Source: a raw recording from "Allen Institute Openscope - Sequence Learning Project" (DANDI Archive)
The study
Head-fixed mice on a running wheel passively watch three 2 s natural movie clips (A, B, C: greyscale close-ups of mice and their surroundings) while a two-photon microscope images visual cortical areas. Random-order sessions precede and follow training in the fixed order A-B-C. The study asks whether neurons come to predict a learned sequence, and whether this is common to several areas.

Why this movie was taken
One of many recordings in the collection, not chosen for what it shows and possibly uneventful. Training session, repeats 255-265 of 500, one earlier training session on record; awake male mouse, 101 days old, Cux2-CreERT2;Camk2a-tTA;Ai93. Lateromedial visual cortex (LM), 255 µm deep. GCaMP6f in upper-layer excitatory neurons brightens when a cell fires. Left: fluorescence, fixed contrast. Right: the same field as dF/F against each pixel's median in this clip, black 0% to white +33%, smoothed more; flickering speckle is noise. Pixels 1.21 µm. 142 frames, each averaging 4 raw frames (about 0.42 s apart), 0-59.26 s, so brief events are blurred. Motion-corrected by the authors; bleaching uncorrected. Clips run back to back: B -1.2 s, C 0.8, A 2.8, B 4.8, then on in this order every 2 s to B at 58.8. Recorded running speed is 0 cm/s throughout.

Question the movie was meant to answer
Which cells, if any, change in brightness during the repeated sequence, when, and is there any relation to particular clips?

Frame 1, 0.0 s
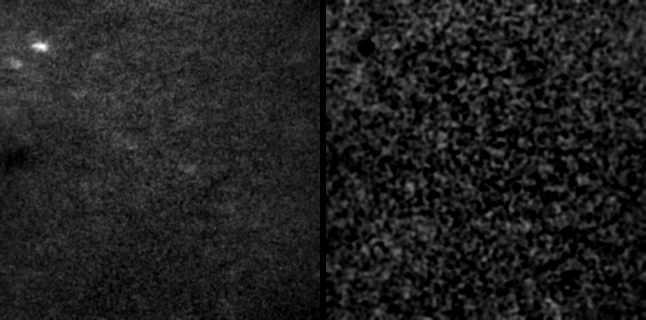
This is a sheet of layer 2/3 in the lateromedial area (LM), a higher visual area that receives strong input from primary visual cortex. The Cux2 driver confines GCaMP6f to upper-layer excitatory neurons. Spikes open voltage-gated calcium channels, calcium binds the sensor and the soma brightens, then fades over hundreds of milliseconds as calcium is cleared. In mouse visual cortex, such neurons usually fire sparsely, and responses to natural movies vary from repeat to repeat. After more than 250 repeats of A-B-C, recurrent and feedback inputs could carry information about the next clip. However, activity locked to one clip could equally be ordinary visual tuning, and a fixed order alone cannot separate the two.

Clip B is playing and the mouse is stationary, so running is not driving the network. Most of the population looks quiet: only two somata stand out clearly, close together, above dim neuropil and a few faint cell-like spots, and no soma rises convincingly above the dF/F noise. The brightest cell is actually below its own clip median, appearing as a soma-sized dark disc in dF/F. Its calcium is therefore probably higher for much of the coming minute, so it is the one to watch. The dark patch at the field's edge is probably a blood vessel's shadow.

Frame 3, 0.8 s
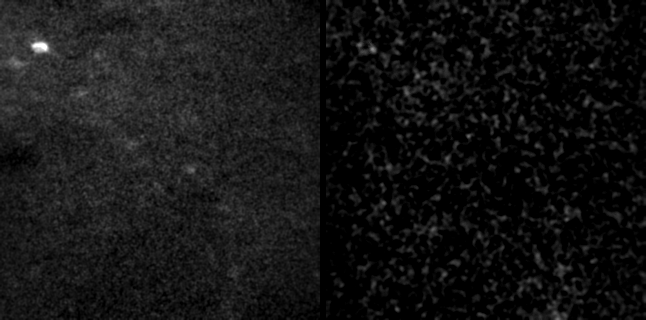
The brightest neuron gains calcium at the B-to-C changeover. It stays about a tenth below its clip median at 0.0 and 0.4 s, then rises in one step by 0.8 s to slightly above it, and its dark disc in dF/F disappears. In absolute level it has only returned to its typical brightness, but the step itself is large and abrupt, so a short burst of spikes as C appears is the best explanation. The 0.42 s averaging makes an early response to C more natural than a late response to B without excluding either, and one passage cannot show clip preference or prediction.

A small axial shift of the brain is a weaker alternative: the neighbouring soma dims slightly, but the contrast of the resting somata across the rest of the field hardly changes and there is no sizeable sideways displacement. The initial dark disc therefore probably did mean low calcium. The surrounding neuropil falls slightly in dF/F, which could be reduced shared input. No other soma clearly fires.

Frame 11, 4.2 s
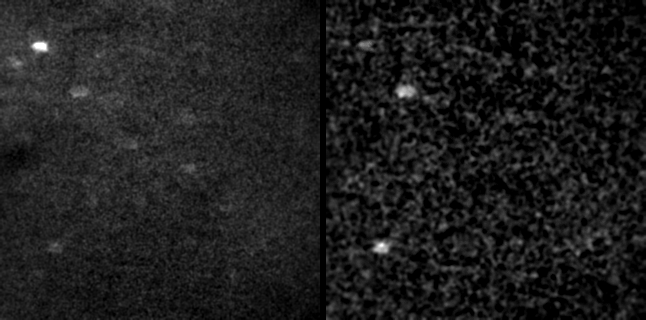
Sparse firing has begun: four neurons brighten at staggered times, while the rest of the population stays near baseline. A soma below the brightest cell is already up at 1.7 s, 0.9 s into clip C, and peaks at 2.1 s, when a second soma close by joins it. The first has largely faded by 2.5 s. The second peaks then, just as the brightest neuron steps up at the end of C, and these two decay through the first half of A and are near baseline by 3.8 s. These are the fast rise and slower fall expected of GCaMP6f after short bursts, and the longer signal probably reflects more spikes.

At 4.2 s, late in A, the first cell fires again, alongside a new cell far from the group. Having fired in both C and A, it is not selective for one clip here; shared image features or spontaneous activity could explain this. The others need more repeats. Because the cells brighten separately rather than all together, axial shift is a poor explanation for these transients.

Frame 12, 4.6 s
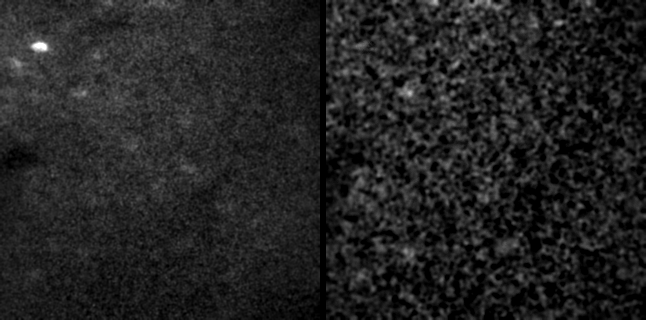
Both neurons that fired late in clip A are clearing calcium, at different rates. The cell in the upper group keeps roughly half of its signal 0.4 s later, with a ragged outline in dF/F, whereas the distant one is nearly lost in the noise. GCaMP6f can fall this much in one averaged frame after a brief burst, so fewer spikes in the distant cell would explain the difference. The resting somata keep their contrast across the field, and sideways displacement is too small to matter, so tissue movement is not needed to explain these decays, although a slight axial change cannot be excluded.

The neuropil rises modestly over much of the field, more toward the upper side, and a few patches light up along the upper border. Shared synaptic and axonal activity could do this. No new soma within the field clearly fires, so nothing here shows the network anticipating clip B, due in 0.2 s.

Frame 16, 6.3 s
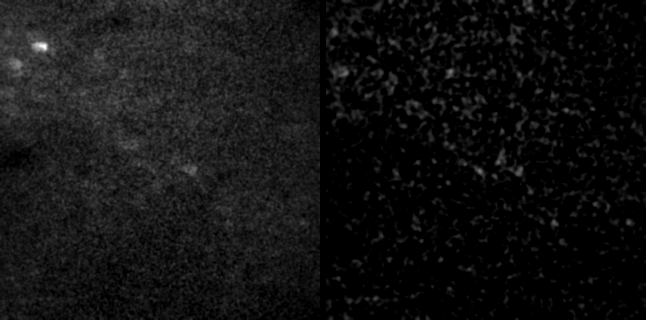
A neuron at the field's edge, below the bright pair, fires a burst around the start of clip B. Absent at 4.6 s, it is bright by 5.0 s, 0.2 s after B began, then weakens at 5.5 and 5.9 s and is lost in the noise by 6.3 s. That fast rise and roughly one-second fall fits GCaMP6f after several spikes. An early response to B, spiking begun in the last moments of A, and spontaneous firing all remain possible on one pass. A structure cut off by the upper border also flashes at 5.0 s, probably another cell or dendrite.

At 5.5 s a second spot flashes beside the dimmer of the bright pair and is gone one frame later, perhaps a brief burst. The brightest neuron sinks below its median through 5.5 and 5.9 s and is lowest at 6.3 s, late in B, as it was at the start: a match worth testing.

By 6.3 s the neuropil falls across the field. The resting somata lose a little contrast with it rather than sharpening, so reduced shared input or a general dip in brightness fits as well as movement.

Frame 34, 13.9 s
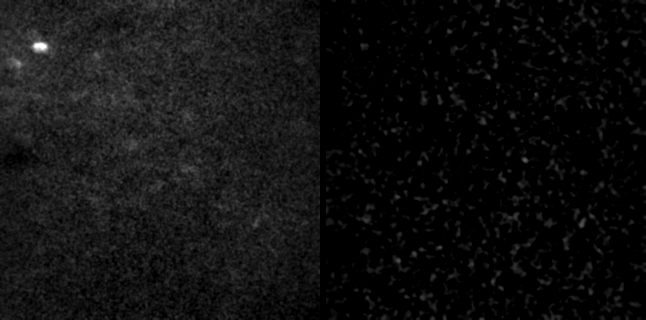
A second bout of sparse firing runs from the end of clip B through C and A. It starts with the strongest transient yet: a mid-field neuron, barely visible before, saturates the dF/F scale at 6.7 s with a short process lit beside it, probably a dendrite invaded by back-propagating spikes, and fades over the next second. The brightest neuron begins to rise in the same frame, as B gives way to C, and saturates at 7.1 s, 0.3 s into C. After a dip at 8.0 s it rises again late in C and stays raised through A, then returns to its median by 11.8 s. A third neuron, well below it, is almost silent until 8.8 s, when A starts; it saturates until 9.7 s and is a trace by 11.3 s, which needs repeated spikes. At 10.1 s the cell below the brightest one is weakly active late in A, as at 4.2 s.

A small process-like structure on the far side lights at 12.2 s, late in B, and again at 13.0 s. In that frame, 0.2 s into the next C, the brightest neuron steps up sharply again and is back near its median by 13.9 s. It has thus risen at all three C onsets so far, which suggests a response to the start of C, though order alone cannot exclude expectation.

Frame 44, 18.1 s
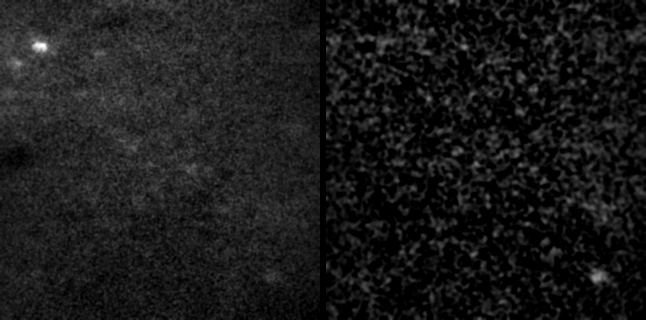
The brightest neuron fires a second time at the end of the same clip C. It is near its median at 13.9 and 14.3 s, saturates the dF/F scale at 14.7 s, around the C-to-A changeover, is much weaker at 15.1 s and close to baseline by 16.0 s. Its neighbours do not rise with it, so spiking explains this better than tissue movement. A similar second rise closed C at 2.5 s and, more weakly, at 8.4 s, so the neuron seems to have two firing moments tied to C: its onset and its end. The averaged frame reaches just past the changeover, so the second could be tuning to C's last images, anticipation of A, or a response to A's first images.

During B it falls silent again, and by 17.7 and 18.1 s it is below its median, as in both earlier B clips. A distant soma brightens at 17.7 s, 0.9 s into B, and is weaker but still visible at 18.1 s, probably a small burst. Neuropil rises across the field at the same time, so shared input, or a slight focus change, may contribute to that spot.

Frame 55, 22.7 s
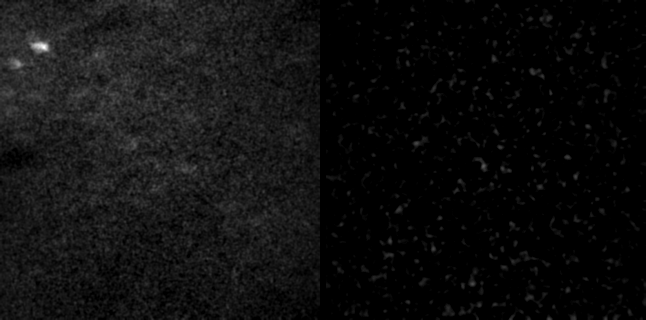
The layer stays mostly quiet through this pass of clip C and into A, and the brightest neuron breaks its pattern. It sinks further as B ends, shows no step when C begins at 18.8 s, and stays well below its median throughout C and the following A. With consecutive frames all low, a missed response is unlikely: this is the first C onset at which it fails to rise. In V1, firing episodes during a natural movie keep their timing while their strength varies between repeats [PMC8397750], so a failure in one pass does not by itself argue against a link to C.

The distant soma active in B has faded by 18.9 s, consistent with a short burst. The mid-field neuron that burst at 6.7 s brightens weakly at 18.5 s, again late in B, and fades early in C; a faint spot near the far edge follows. None persists.

By 22.7 s, 0.1 s before B, fluorescence falls across almost the whole field and the resting somata lose contrast. Lower shared neuropil activity, brain movement along the optical axis or an imaging fluctuation could do this; it cannot be read as anticipation of B.

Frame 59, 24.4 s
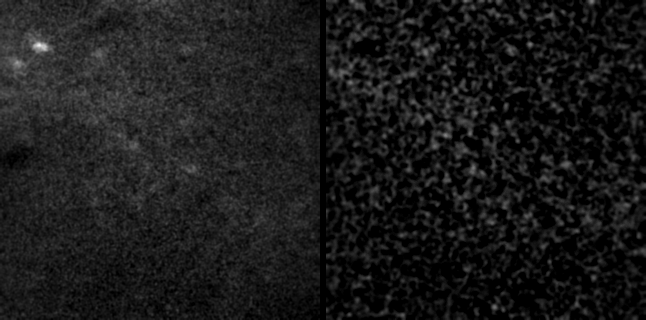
The neuropil, the mesh of axons and dendrites between the somata, recovers gradually during clip B, while no soma convincingly fires. Its signal is lowest at 23.1 s, 0.3 s into B, then climbs through 24.4 s, most clearly in the neuropil-rich region around and below the bright pair. A build-up over more than a second could reflect growing shared synaptic input. However, the presumed vessel shadow and faint somata also change appearance, so slow brain movement could contribute. A rise also accompanied the previous B, but the neuropil fell at a similar point in B at 6.3 s, so this is not a dependable response to the clip.

The brightest neuron remains below its median, a dark gap at 24.4 s within the raised neuropil. Low firing in B is its most consistent feature so far, but it was also quiet in the preceding C. A soma-sized spot beside it at 24.0 s is gone by 24.4 s, too brief to call firing.

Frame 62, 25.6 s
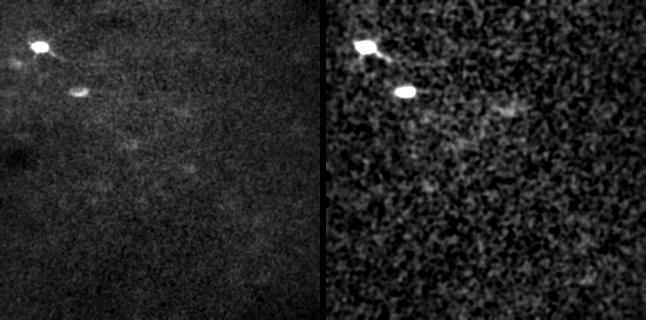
Two neurons fire strong bursts early in clip C, and the brightest neuron starts first. In the frame at the B-to-C changeover, 24.8 s, it jumps by about a fifth from its deep low, which only brings it just above its median and so leaves a faint trace in dF/F. It climbs further at 25.2 s and saturates at 25.6 s, so its spiking continued or intensified. The neuron below it is still silent at 24.8 s, saturates the dF/F scale at 25.2 s, 0.4 s into C, and is already dimmer at 25.6 s, consistent with a brief burst. A process leaving the brightest soma lights up at 25.6 s, probably a proximal dendrite with calcium admitted by back-propagating spikes.

Such large, staggered changes are not explained by movement. The brightest neuron has now stepped up at four of five C onsets, within about one averaged frame of the changeover each time, so its timing is more regular than its amplitude. That supports tuning to the start of C; a learned expectation of C could look similar. Neuropil rises modestly at 25.6 s, perhaps through shared input or focus.

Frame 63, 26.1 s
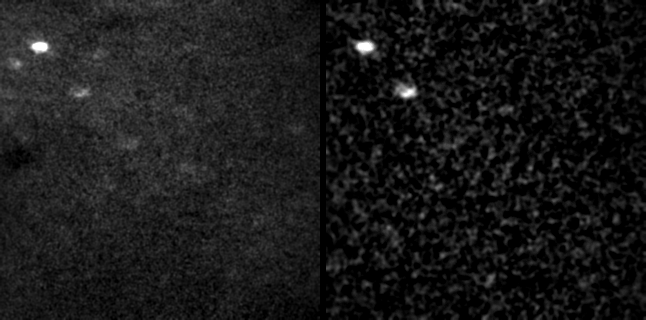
Both neurons are now clearing calcium, but at different rates. The lower cell drops from a saturated soma to a ragged remnant 1.3 s into clip C, fitting a brief burst that has ended. The brightest neuron still saturates the dF/F scale over a smaller area, so it has either kept firing or started from a larger calcium load; the saturation hides which.

Its process has vanished from view within one averaged frame. Thin dendrites usually clear calcium faster than somata because of their high surface-to-volume ratio, so this could mean that back-propagating spikes have slowed or stopped. However, the neuropil also falls, a faint soma beside the bright cell sharpens and the presumed vessel shadow changes outline, so the process may simply have left focus. The same shift could explain part of the lower cell's uneven fade. No new soma clearly joins, so this remains a response of two cells rather than of the population.

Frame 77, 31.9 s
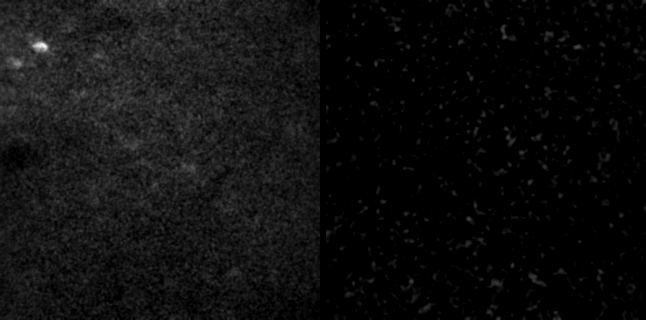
The brightest neuron fires again at the end of clip C. Its saturated dF/F area, which had shrunk by 26.1 s, more than doubles at 26.5 s, when calcium clearance alone should have reduced it further, stays large at 26.9 s, just into A, and is almost gone by 27.3 s. The lower cell has faded by then, so its burst was briefer. This is another pass with activity at both the start and the end of C. A separate soma near mid-field flashes alone at 27.7 s, in A.

By 28.2 s the brightest neuron is close to its median, yet at 28.6 s, in a frame spanning the A-to-B changeover, it is clearly up again with the surrounding tissue low, and it is already declining at 29.0 s. A fresh burst explains this best, so the neuron is not strictly confined to C. By 29.8 s it has faded, while a soma below the bright pair, the one that fired at 2.1-2.5 s, rises weakly and is lost by 31.1 s.

The next C brings only a small rise at 31.1 s and none by 31.9 s, 1.1 s in. Fluorescence is low almost everywhere then, so reduced shared input or imaging changes may contribute. This is a second weak or failed pass.

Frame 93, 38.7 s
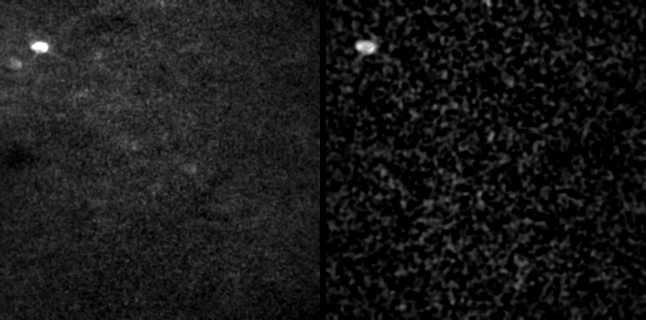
The brightest neuron fires twice in this clip C, once at each end. After staying low through the preceding C, A and B, it steps up by more than a fifth at 37.0 s, 0.2 s into C, with short processes visible around its soma, and falls below its median by 38.2 s. At 38.7 s, around the C-to-A changeover, it is sharply bright again. A single long response would not dip in between, so these are two separate bursts, as in the pass that ended at 14.7 s. Strong responses have now begun with C in five of seven passes. Tuning to two moments of the clip is the simplest account; anticipation of A or a response to its first images could still explain the second burst.

Other cells fire sparsely. One, with what is probably a short dendrite, brightens at 33.2 s, early in A, and another at 35.7 s, in B. At 36.6 s, 0.2 s before C, the narrow far-side structure that lit at 12.2-13.0 s appears again, its second time near the B-to-C changeover. At 37.8 s a mid-field soma fires, and at 38.2 s the cell below the brightest neuron, 1.4 s into C. Neuropil rises modestly at 33.2 and 38.7 s, following no consistent clip.

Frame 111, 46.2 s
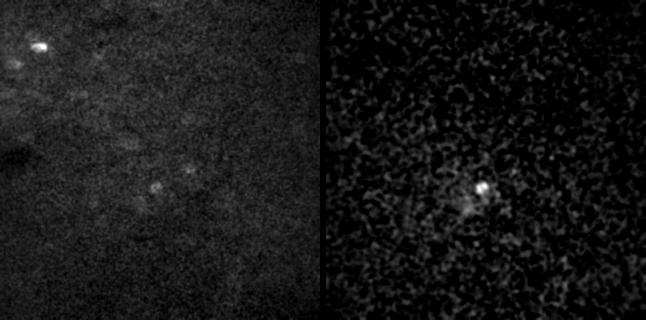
The brightest neuron repeats its two-part response to clip C. Below its median through late B, it steps up by more than a fifth at 42.9 s, 0.1 s into C, holds at 43.3 s, returns to about its median by 43.7-44.1 s, then rises again at 44.6 s, around the C-to-A changeover, and is fading at 45.0 s. The weak signal at 45.0 s is therefore the tail of that second burst, not a separate response well into A. Six of eight passes of C now begin with a clear rise, so the link to C is strengthening although its strength still varies.

Weaker activity passes among other cells. One with an elongated, probably dendritic extension brightens at 41.2 s, early in B. The cell below the brightest neuron is faintly active at 43.7 s, mid-C, as it was in the previous C.

A neuron in the middle of the field then fires a clear burst in clip A. Undetectable at 45.8 s, its soma is sharply raised at 46.2 s, 1.4 s into A. A faint rim around a darker centre fits GCaMP6f being largely excluded from the nucleus. The diffuse glow beside it could be its own out-of-focus dendrites, a second active cell or local neuropil.

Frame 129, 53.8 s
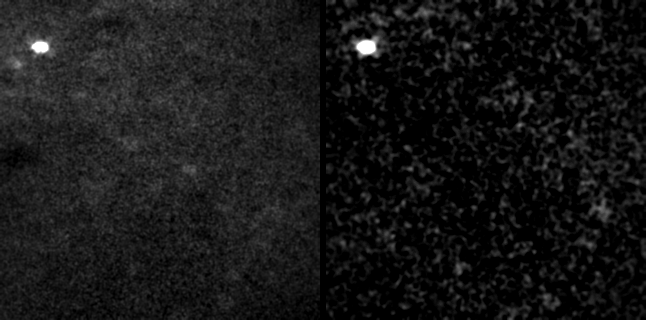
The brightest neuron gives its usual responses to clip C and then fires its longest burst so far, outside C. It rises as C begins, peaking at 49.2 s, drops below its median by 50.0 s and rises again from 50.4 s, late in C, staying up at 50.9 and 51.3 s. Calcium nearly clears at 51.7 s, and a new burst then saturates the dF/F scale at 52.1 s, 1.3 s into A, with several processes lit around the soma. These are probably proximal dendrites carrying calcium from back-propagating spikes. They are gone by 53.0 s, as thin dendrites clear calcium quickly, while the soma is still saturated at 53.8 s, 1.0 s into B. The dip at 51.7 s separates this burst from the response to C, so it probably has a different cause, perhaps spontaneous bursting.

The mid-field neuron is lost by 46.7 s. A far-edge cell fires weakly at 48.8 s, as C begins. The cell below the brightest neuron brightens at 50.4 s, late in C, and the edge cell that fired at 5.0 s is weakly up at 50.9-51.3 s, early in A. The field-wide dip at 49.6-50.0 s probably reflects movement along the optical axis, an imaging fluctuation or reduced neuropil activity.

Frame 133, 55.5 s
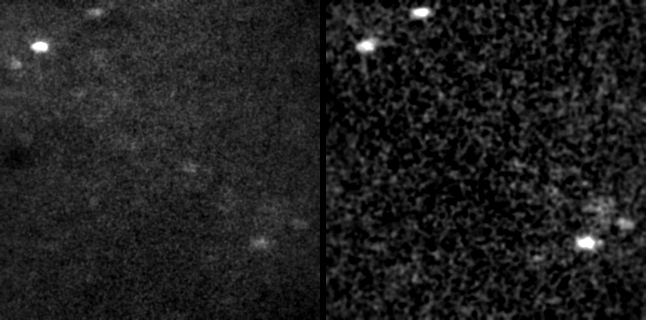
A sequence of separate neurons fires around the B-to-C changeover, the busiest moment for several passes. A cell near the upper edge and another at the far side of the field are already rising at 54.6 s, 0.2 s before C, and both saturate dF/F at 55.1 s. By 55.5 s the far cell has mostly faded, a brief burst, while the upper one stays high, so it probably fired longer. A third cell near the far one goes from undetectable to saturated at 55.5 s, 0.7 s into C, with a diffuse glow nearby that could be local neuropil.

Starting around the changeover looks like anticipation, but late-B tuning, a response to C's first images within the averaged frame, or spontaneous firing fits equally. The far cell also fired weakly at the previous B-to-C changeover, 48.8 s, so it may be tuned to that moment; the group as a whole has no precedent.

The brightest neuron is still clearing calcium from its long burst and shows no distinct step as C begins. Its decline pauses at 55.1-55.5 s, which could hide a small response; the brighter dF/F at 55.5 s largely matches the neuropil rise around it.

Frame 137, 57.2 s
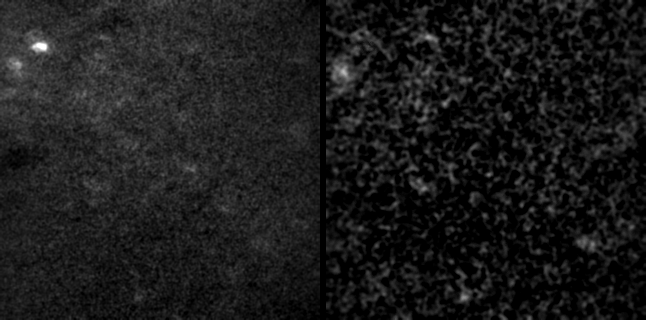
The bout of firing peaks in clip C and then dies out cell by cell. At 55.9 s, 1.1 s into C, two more neurons fire, one between the mid-field and far cells and another toward the lower edge. Both are much weaker at 56.3 s, fitting brief bursts. The third cell of the sequence stays saturated in dF/F until 56.3 s, then fades to a trace by 57.2 s, so it probably fired for longer.

The brightest neuron declines smoothly and is back at its median by 57.2 s, 0.4 s into A. With no second rise at the end of this C, what it shows is mainly the slow tail of its long burst, and high calcium left over may mask small responses. A spot beside its dimmer neighbour then rises moderately, at the place that flashed at 5.5 s; it may be a weakly active cell, but nearby neuropil is raised too, so focus may contribute.

Staggered onsets and unequal decays indicate separate spiking. Earlier passes of C did not recruit this group, so shared images alone do not explain it; a spontaneous rise in excitability is plausible.

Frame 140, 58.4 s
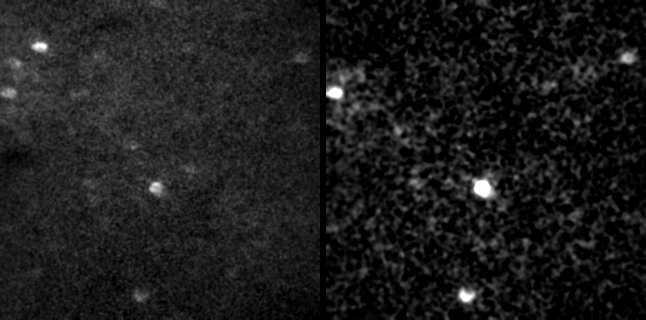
Late in clip A, several widely separated neurons fire almost together. The mid-field cell starts first: it is moderately raised at 58.0 s, then saturates dF/F at 58.4 s, 0.4 s before B, so its spiking has continued or intensified. In the same step, a cell at the field's edge below the bright pair and one near the lower edge jump to saturation, and another on the far side rises moderately. A separate cell, some 80 µm from the mid-field one, is equally raised at 58.0 s but already fading at 58.4 s.

By position, the mid-field cell is the one that fired late in A at 46.2 s, and the edge cell the one that fired around the A-to-B changeover at 5.0 s. Each has now been strongly active at this stage of the sequence twice in ten passes. Tuning to late A, anticipation of B or renewed shared excitability all fit, but no comparable group fired in earlier passes.

The brightest neuron stays at or below its median while the rise beside its dimmer neighbour shrinks away, so this is selective recruitment, not a field-wide focus change.

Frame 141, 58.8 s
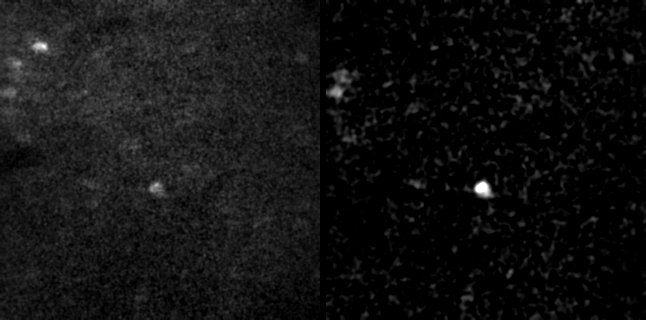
The late-A bout breaks up just as clip B begins, with each neuron losing calcium to a different extent. The mid-field cell still saturates dF/F, but over a slightly smaller area and with a dimmer soma, so it had probably fired more spikes, or is still firing weakly. The edge cell below the bright pair drops to a moderate signal, while the cells near the lower edge and on the far side are almost lost in the noise. GCaMP6f can clear that quickly after a few spikes, so brief bursts ending near the changeover are plausible.

However, the neuropil falls across most of the field, faint somata blur and the presumed vessel shadow changes shape. Brain movement may therefore exaggerate these decays, and weaker shared input could also lower the neuropil. No new soma convincingly fires as B starts. The bout's decline near the boundary does not show that it predicted B, since this grouping appeared in only one pass.

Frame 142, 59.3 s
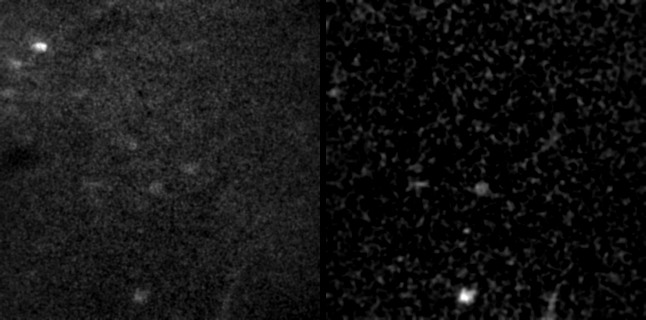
The late-A group has separated further by 0.5 s into clip B. The mid-field neuron drops from a saturated dF/F signal to a faint soma, so its spiking has probably stopped, and the edge cell below the bright pair is nearly at baseline. The neuron near the lower edge instead brightens strongly again after almost vanishing at 58.8 s. A second burst, early in B, is the simplest reading. A thin process, probably a dendrite, appears near the same edge, so tissue returning to focus may contribute, although resting somata elsewhere hardly change in contrast.

The brightest neuron stays below its median in B, as usual. Over the minute it stepped up at seven of ten C onsets and fired again around the end of C in most of those passes, so it has a real, though variable, relation to C; its extra bursts around the A-to-B changeover and late in A show that C is not its only drive. Most other cells fired once or twice. Fixed order leaves visual tuning and learned expectation inseparable, so prediction is not demonstrated.

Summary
In LM layer 2/3, sparse spiking admits calcium, GCaMP6f brightens individual somata, and the signal fades as calcium is cleared. Most neurons stayed near baseline, while a few burst at different times. The brightest neuron was the most active and followed the sequence: it stepped up as clip C began at 0.8, 6.7-7.1, 13.0, 24.8, 37.0, 42.9 and 48.8-49.2 s, and often again as C ended (2.5, 8.4, 14.7, 26.5, 38.7, 44.6, 50.4 s). It also burst at 28.6 s and, for longest, from 52.1 s in A to beyond 53.8 s in B. The cell below it fired from 1.7 s, at 4.2 s and most strongly at 25.2 s. Strong isolated bursts came from a neuron with a lit process at 6.7 s and another at 8.8-10.1 s. More cells fired near the end: a staggered group around the B-to-C changeover (54.6-56.3 s) and several in late A (58.4 s). By 59.3 s the mid-field cell was faint, while one near the lower edge was bright again.

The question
Yes: individual cells change, and one is related to C. Of the brightest neuron's 14 largest single-frame rises, 12 fell at the onset or the end of C, windows covering about a sixth of the frames. It rose clearly at seven of ten C onsets, failed at 18.8 s, rose only weakly at 30.8 s, and showed no step at 54.8 s while still clearing its long burst. These rises did not follow field brightness or focus. The end-of-C rises reach across the changeover, so they could belong to C's last images, to expectation of A or to A's first images. In this mouse's session a day earlier, when it was running, a cell at the matching position rose at nine of ten C onsets and rarely at A or B. In a later random-order session, imaged 14 µm shallower, the matching cell changed little and not reliably with C, but depth and behaviour also differed. The lower cell was active in mid or late C in several passes, though also in A. The mid-field cell (46.2, 58.0-58.4 s) and edge cell (5.0, 58.4 s) recurred around late A, and a far cell at B-to-C (48.8, 54.6 s), too rarely to judge. Prediction is neither shown nor excluded.

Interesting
1. The brightest neuron's two-part response kept its timing while its strength varied, and failed when its calcium level was low for many seconds (18-24 s). V1 neurons show movie episodes with stable timing and unstable gain [PMC8397750]. Slow changes in arousal could set the gain; confidence is moderate for the timing, low for the cause. Compare response size with pupil and face movement, and play C after A, B and grey with this cell in the same plane.

2. Processes beside the brightest soma lit during strong bursts (25.6, 52.1-52.5 s) and vanished within one frame while the soma stayed saturated (26.1, 53.0 s). Back-propagating spikes with faster dendritic clearance would explain this; confidence is moderate, as focus may contribute. Image several depths at higher speed, paired with electrical recording.

3. Firing became more shared in the last five seconds, although the mouse never ran. Separate onsets make focus a poor explanation. A rise in arousal or local excitability could be responsible; confidence is low, since this is one episode. Field-wide dips (22.7, 31.9, 49.6-50.0 s) lowered neuropil and resting-soma contrast together without sideways displacement, so axial movement, imaging brightness and shared input remain possible. A calcium-insensitive red marker would separate them.

